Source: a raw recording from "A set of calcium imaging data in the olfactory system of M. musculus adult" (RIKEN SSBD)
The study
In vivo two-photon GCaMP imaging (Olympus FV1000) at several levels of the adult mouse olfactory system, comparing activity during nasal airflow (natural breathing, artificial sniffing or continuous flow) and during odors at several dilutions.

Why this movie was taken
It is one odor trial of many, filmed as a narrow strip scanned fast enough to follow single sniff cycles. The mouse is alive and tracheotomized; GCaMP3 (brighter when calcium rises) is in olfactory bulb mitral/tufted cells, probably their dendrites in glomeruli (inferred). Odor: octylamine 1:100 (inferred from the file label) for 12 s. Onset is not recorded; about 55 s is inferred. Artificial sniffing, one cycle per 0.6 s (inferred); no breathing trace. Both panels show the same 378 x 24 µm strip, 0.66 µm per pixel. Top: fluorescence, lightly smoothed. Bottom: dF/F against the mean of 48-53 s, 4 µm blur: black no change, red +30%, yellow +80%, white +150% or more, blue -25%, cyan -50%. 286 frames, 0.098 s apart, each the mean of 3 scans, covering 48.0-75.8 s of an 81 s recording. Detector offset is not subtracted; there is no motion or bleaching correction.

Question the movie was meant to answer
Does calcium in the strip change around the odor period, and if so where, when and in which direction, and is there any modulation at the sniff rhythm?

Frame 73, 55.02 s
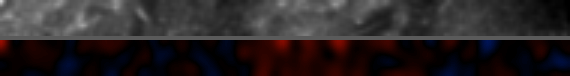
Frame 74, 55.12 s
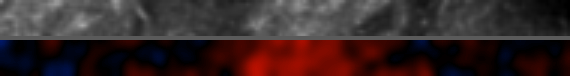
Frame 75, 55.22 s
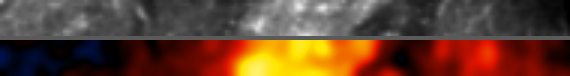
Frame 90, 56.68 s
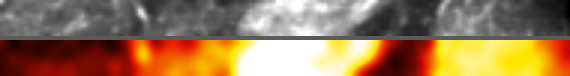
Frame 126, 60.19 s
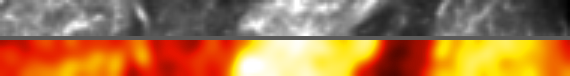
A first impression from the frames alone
Octylamine advances the sniff-locked pulse by about 0.1 s. Measured in the notes: odor peaks near 55.5, 56.0 and 56.6 s come about 0.1 s earlier than the pre-odor rhythm predicts. The first surge at 55.12 s also starts while the last airflow pulse should still be falling, which fits an advanced drive. Inference: airflow and odor excite this glomerulus at different points of the same inhalation, or stronger drive reaches threshold sooner. Within one glomerulus, phase could then signal whether the input is mechanical or chemical. A large signal on a slow, nonlinear indicator could shift peak times, and the pre-odor pulse is only a few percent, so its phase is less certain.

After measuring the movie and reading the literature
Odor makes the sniff-locked pulse come earlier
In a mouse whose nose is ventilated about every 0.6 s, part of the olfactory bulb pulses weakly with air alone, and when octylamine arrives the pulse becomes about five times larger and peaks roughly 0.1 s earlier in each cycle in all four repeat trials, although the cause could not be settled without a pump record.

The tests that would settle the cause cannot be run here: there is no pump trace, blank-air trial, dilution series or receptor-axon recording. What can be tested is the timing itself.

In this mouse the nose is ventilated at a fixed rhythm, inferred as one cycle per 0.6 s. Before odor, two glomeruli pulse with it by about 5%. When octylamine arrives the pulse grows about fivefold and peaks earlier. On a 0.6 s clock the middle glomerulus leads by 99-134 ms in 16 of 16 odor windows from 4 of 4 trials, and the third by 57-123 ms in 16 of 16. Pre-odor splits differ by only 19 ms SD. Averaging, sampling, clipping and image motion do not produce it. The weak point is the clock: within the error of the pre-odor frequency the middle advance could be about 70-130 ms. With frequency left free, the third glomerulus shift is small, and one of eight intervals includes zero. The left glomerulus is not early at first; only 7 of its 16 windows are. The first odor peak in this movie is just 25 ms early.

I favor a real change in the timing of drive, at about 55%. The surge starts at nearly the same phase of the old clock in all four trials. In this trial the shift holds while dF/F falls from 1.91 to 1.06. Two rivals remain serious. A shift of the sniff clock near valve opening would move all glomeruli together; middle and third do stay nearly in step, and by late odor the left glomerulus has its pre-odor lag again in three of four trials. The indicator alone gives a median advance of 55 ms and at most 82 ms in data-like simulations, which touches the low end of the measured range.

That phase tells mechanical from chemical input is untested; stronger drive reaching threshold sooner would do the same.

The kind of effect is known. Putative mitral cells in anesthetized mice advance their spikes from 269 to 207 ms after inhalation during excitatory odor responses. The probable source, Iwata et al. 2017, is titled for mechanosensory-based phase coding but could not be read; the record has no text. What is left as new is only this odor, these glomeruli and the size, in probably one animal.

After odor the middle glomerulus moves further ahead in all four trials, but lingering odor, saturation or a changed flow or clock could explain it. The advance is repeatable; its cause is open.

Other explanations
1. Sniff clock shifts near valve opening: about 20%. For: middle and third move nearly together; the left ends with a similar advance in 3 of 4 trials; post-odor pulse frequency reads 1.70-1.74 Hz in both glomeruli rather than 1.67. Against: the surge onset still fits the old clock, the first peak is only 24-57 ms early in the middle, and the left glomerulus follows a different course early on. Left's pre-odor pulse is only 2-3 SE, so it is a poor reference.
2. Indicator nonlinearity alone, unshifted input: about 17%. A 20,000-draw binding model left 276 data-like cases: median -55 ms, extreme -82 ms, 0.4% at -80 ms or more. That overlaps the low end of the measured range (about -70 ms). Against: the shift is flat or grows as dF/F falls, and in FOV1_4 reaches -178 ms by 72 s at a pulse amplitude of 0.10. The model is simplified and did not simulate the post-odor period.
3. Extra flow or pressure at valve opening moving the mechanical response: about 6%. Needs a blank trial.
4. Noise, motion, clipping, averaging or sampling: about 2%. Tested and rejected.

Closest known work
PMC7378796 (opened), nearest: putative mitral cells in anesthetized mice spike earlier during excitatory odor responses than at baseline (206.7 vs 268.6 ms from inhalation, p = 0.002), graded with firing rate; putative tufted cells do not. It credits Fukunaga 2012 and Igarashi 2012. Same: odor advances the air-locked phase of bulb output. Different: spikes in single cells under recorded sniffing, not glomerular GCaMP3 under artificial sniffing; 62 ms rather than about 100 ms. Left as new: only this odor, these glomeruli and the size.
PMC6306510 (opened): latency shortens with concentration or faster inhalation, by about 16-18 ms; gives the stronger-drive account. Different: does not compare air with odor.
PMC13116878 (opened): cites Iwata 2017 for airflow responses in about 50% of glomeruli at the axon level and 80% at mitral dendrites. Different: basal activity, no phase shift.
PMC3027679 (opened): airflow alone drives mitral/tufted rhythm in rats; the passages read show no air-versus-odor phase test.
PMC10957668 (opened): review; mitral and tufted cells fire at different respiratory phases.
PMC3610170 (opened): my search words had no match.
Iwata 2017: not open, not read.

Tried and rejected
Free-frequency joint fit as main measure: biased by up to +34 ms. The fixed 0.6 s fit is unbiased on injected shifts but depends on the assumed clock.
First-surge onset as proof of an early drive: weak, because a larger drive on a low baseline lifts the signal before the old trough anyway.
Different phases in different regions as strong evidence against a clock shift: weakened after a check, because the left glomerulus was already 86-159 ms later than the middle before odor.
Left glomerulus as an independent clock: its pre-odor pulse is about 1% or less, 2-3 SE.
Grid forward model: at most -18 ms, but only 10 data-like cases; replaced by the random-draw model, which allows more.
Subtracting the pre-odor vector: -119 to -130 ms in FOV1_4 in the odor windows, but assumes linear addition.

